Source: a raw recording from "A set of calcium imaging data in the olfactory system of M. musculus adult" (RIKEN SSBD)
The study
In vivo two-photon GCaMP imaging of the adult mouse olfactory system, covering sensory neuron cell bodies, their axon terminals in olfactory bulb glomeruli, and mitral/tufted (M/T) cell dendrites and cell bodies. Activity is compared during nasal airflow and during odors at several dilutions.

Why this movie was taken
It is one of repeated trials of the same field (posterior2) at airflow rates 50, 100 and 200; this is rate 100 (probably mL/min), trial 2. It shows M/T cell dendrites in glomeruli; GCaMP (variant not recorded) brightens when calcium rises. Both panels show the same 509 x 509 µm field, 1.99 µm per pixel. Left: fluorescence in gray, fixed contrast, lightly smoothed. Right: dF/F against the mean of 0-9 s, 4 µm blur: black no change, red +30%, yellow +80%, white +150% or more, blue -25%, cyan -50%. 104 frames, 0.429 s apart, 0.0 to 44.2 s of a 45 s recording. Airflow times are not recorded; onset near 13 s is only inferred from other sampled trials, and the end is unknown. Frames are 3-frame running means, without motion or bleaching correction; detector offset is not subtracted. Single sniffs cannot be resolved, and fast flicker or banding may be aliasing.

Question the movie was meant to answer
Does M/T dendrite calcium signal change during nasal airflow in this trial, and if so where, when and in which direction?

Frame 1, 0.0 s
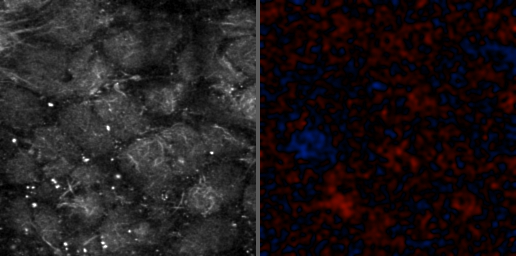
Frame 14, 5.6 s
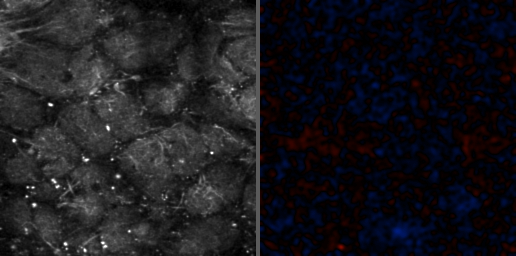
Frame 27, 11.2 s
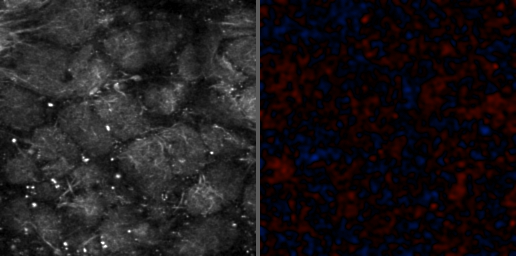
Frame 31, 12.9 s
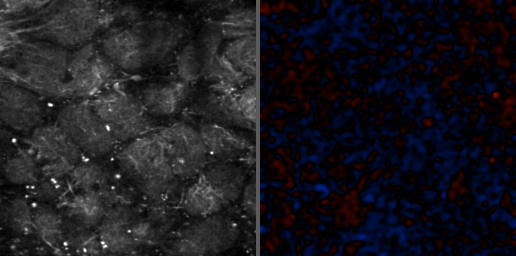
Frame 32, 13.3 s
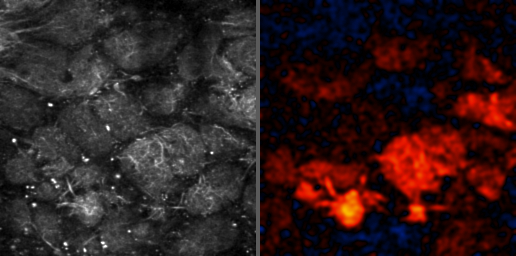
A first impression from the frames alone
The most restless glomeruli before airflow are among those held below rest during it. Seen: the left-side domain, small lower-edge tuft and lower-right tuft show the clearest up-and-down swings at 0-10 s. During 16.7-23.2 s all three sit about 5-12% below their means, with few of their earlier upward excursions. Swings return in the left-side and lower-edge ones after 26 s. Inference: these tufts may have ongoing sensory or intrinsic drive that airflow interrupts or inhibits, whereas quiet tufts have little to lose. This would favour lost tonic drive, although inhibition could also clamp bursting. The oval tuft is an exception: quiet at rest, yet suppressed.

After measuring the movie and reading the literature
Restless glomeruli only loosely predict suppression by airflow
In one patch of a mouse's smell centre, eight of 32 measured clusters fell below rest late in a puff of nasal air; restless clusters were somewhat over-represented among them, but only 6 of the 14 most restless were suppressed, so restlessness is a weak predictor.

The test that would name the cause, imaging sensory terminals with the tufts, cannot be run here; there is also no no-airflow control and only one field. By count, the headline is weak: 6 of the 14 glomeruli with resting s.d. above 3% are suppressed, against 2 of 18 quieter ones (p 0.096).

What is seen is narrower. Swings are genuine in the three named tufts (9.1, 8.8, 4.5% in the main trial, ranks 1, 2, 4) and exceed pixel noise (0.4-0.9%). The lower-right tuft, however, ranks only tenth over six trials. The late dip is genuine and deeper than reported, about 15-20% in the main trial. It occurs in all four focal tufts in 5 of 5 trials at rates 50 and 100; at 200 the left and lower-right tufts stay above rest until about 24 s.

Two corrections matter. The left, lower-right and oval tufts are first excited by +86 to +143% and then undershoot; only the lower-edge tuft falls with almost no excitation. And the oval is not a quiet exception; it ranks sixth of 32.

Across 32 glomeruli, resting variability and late response correlate at -0.56, and at -0.43 without the four focal tufts. The relation holds with variance from other trials and brightness and area control at rates 50 and 100, not at 200 (p 0.09). Repeats reuse the same glomeruli, so they add reliability, not sample size. The relation is not significant within the suppressed eight or in either half split by onset response, and is equally present among unsuppressed glomeruli (-0.47). Much of it may therefore be residual excitation in glomeruli that are quiet at rest, not suppression depth.

At rates 50 and 100 the dip passes the pre-airflow minimum in every trial for three focal tufts, so more than upward bursts is lost. Swings shrink to about 0.4 of rest there, but flattening is field-wide at rate 50 and absent in one suppressed glomerulus.

Processing is unlikely to have produced this: drift is ≤0.6 px and alignment changes nothing, though an unknown detector offset could weaken the correlation to -0.41.

Bulbar inhibition after or over excitation is the best inference, untested. The likely source paper was not readable. The nearest paper opened, PMC3578271, describes inhibited glomeruli and notes that background rate does not by itself decide the response sign, as the exceptions here show. What is left as new is a moderate, single-field correlation.

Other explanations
1. Masking, about 25% as the main source of the correlation: strongly driven glomeruli are quiet at rest and keep residual excitation. For: s.d. vs onset peak -0.40, peak vs dip +0.71; raw-unit test among ROIs without sustained response not significant (-0.32, p 0.19); correlation present in unsuppressed ROIs alone and not significant in either onset half. Against: partial on peak and brightness -0.42, p 0.02; without sustained response -0.48, p 0.04, n=18.

2. Loss or adaptation of sensory drive, about 20%. For: adaptation after excitation fits three focal tufts. Against: the lower-edge tuft dips almost without excitation; PMC3578271 argues inhibited glomerular signals are postsynaptic. Not tested.

3. Shared scaling by indicator level, background or offset, about 5%. Against: all-ROI raw units -0.54; gain predicts a positive swing-peak relation, the opposite is seen. But the true offset is unknown: subtracting 0.02 or 0.04 of full scale weakens rho to -0.53 and -0.41 (p 0.02) at rate 100 and to -0.26 (p 0.15) at 200 with 0.04.

4. Statistical or imaging artefact, about 5%. Against: split-pixel variance, other-trial s.d., drift ≤0.6 px, unchanged by within-movie alignment (-0.55). Tiles give -0.37 (0 of 600 toroidal shifts) and -0.38 (p 0.005) without sustained response.

Scattered light from bright neighbours could inflate small onset peaks (+38 to +60%) in suppressed ROIs; not tested.

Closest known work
NEAREST OPENED: PMC3578271 (passages read). Odor-INHIBITED juxtaglomerular neurons with background firing, and inhibited glomerular neuropil argued to be of bulbar origin. Same: below-rest glomerular calcium. Differs: odor not airflow, dye-loaded, no spontaneous transients in glomerular neuropil. It says ON and INHIBITED background rates overlap, so rate alone does not set the sign; our 8 of 14 restless but unsuppressed ROIs agree.

PMC13116878 (passages read): stable glomerulus-specific basal activity map, with calcium fluctuations in high-basal glomeruli, argued to permit graded decreases. Differs: ratiometric basal level, awake mice; no fluctuation-versus-airflow-suppression test in passages read.

PMC11908152 (passages read): odor suppression in subsets of M/T glomeruli. Differs: odor; no resting-variance test in passages read.

PMC3027679 (passages read): deodorised airflow alters spontaneous rat M/T firing. Differs: single units, respiration-modulated flow.

PMC3610170 (passages read): M/T glomerular odor responses, variability tied to sniffing. PMC12506969, PMC7335155: passages read, not about this. PMC6596515: not open, not read.

LEFT AS NEW: only the moderate anticorrelation of resting M/T fluctuation with late airflow response, in one field.

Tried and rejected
- Strong form, 'the most restless are the suppressed': rejected by count, 6 of 14. Restless but unsuppressed: E, G_ur, I, P, Q, U, W, X. P is below -4% in 100_2, 100_4 and 50_3, so the threshold matters. O and M are suppressed with modest swings (ranks 18, 22).
- Burst-inflated baseline: dip passes the resting minimum in three of four focal tufts.
- Motion: drift ≤0.6 px; alignment leaves rho -0.55.
- Pixel noise: split-pixel covariance.
- One extreme point: without the lower-edge tuft rho -0.52, p 0.003.
- Common resting rhythm: pairwise correlations -0.22 to +0.36.
- Oval as a clean quiet exception: rank 6 of 32.
- Variance loss as specific clamping: field-wide at rate 50; absent in suppressed R.
- Simple silencing of drive as the sole story: three of four focal tufts are first excited.
- Processing: a 3-frame mean damps fast swings and correlates frames but cannot create region-shaped dips lasting several seconds; fixed contrast and gamma were undone, and residual offset shifts percentages and weakens rho.

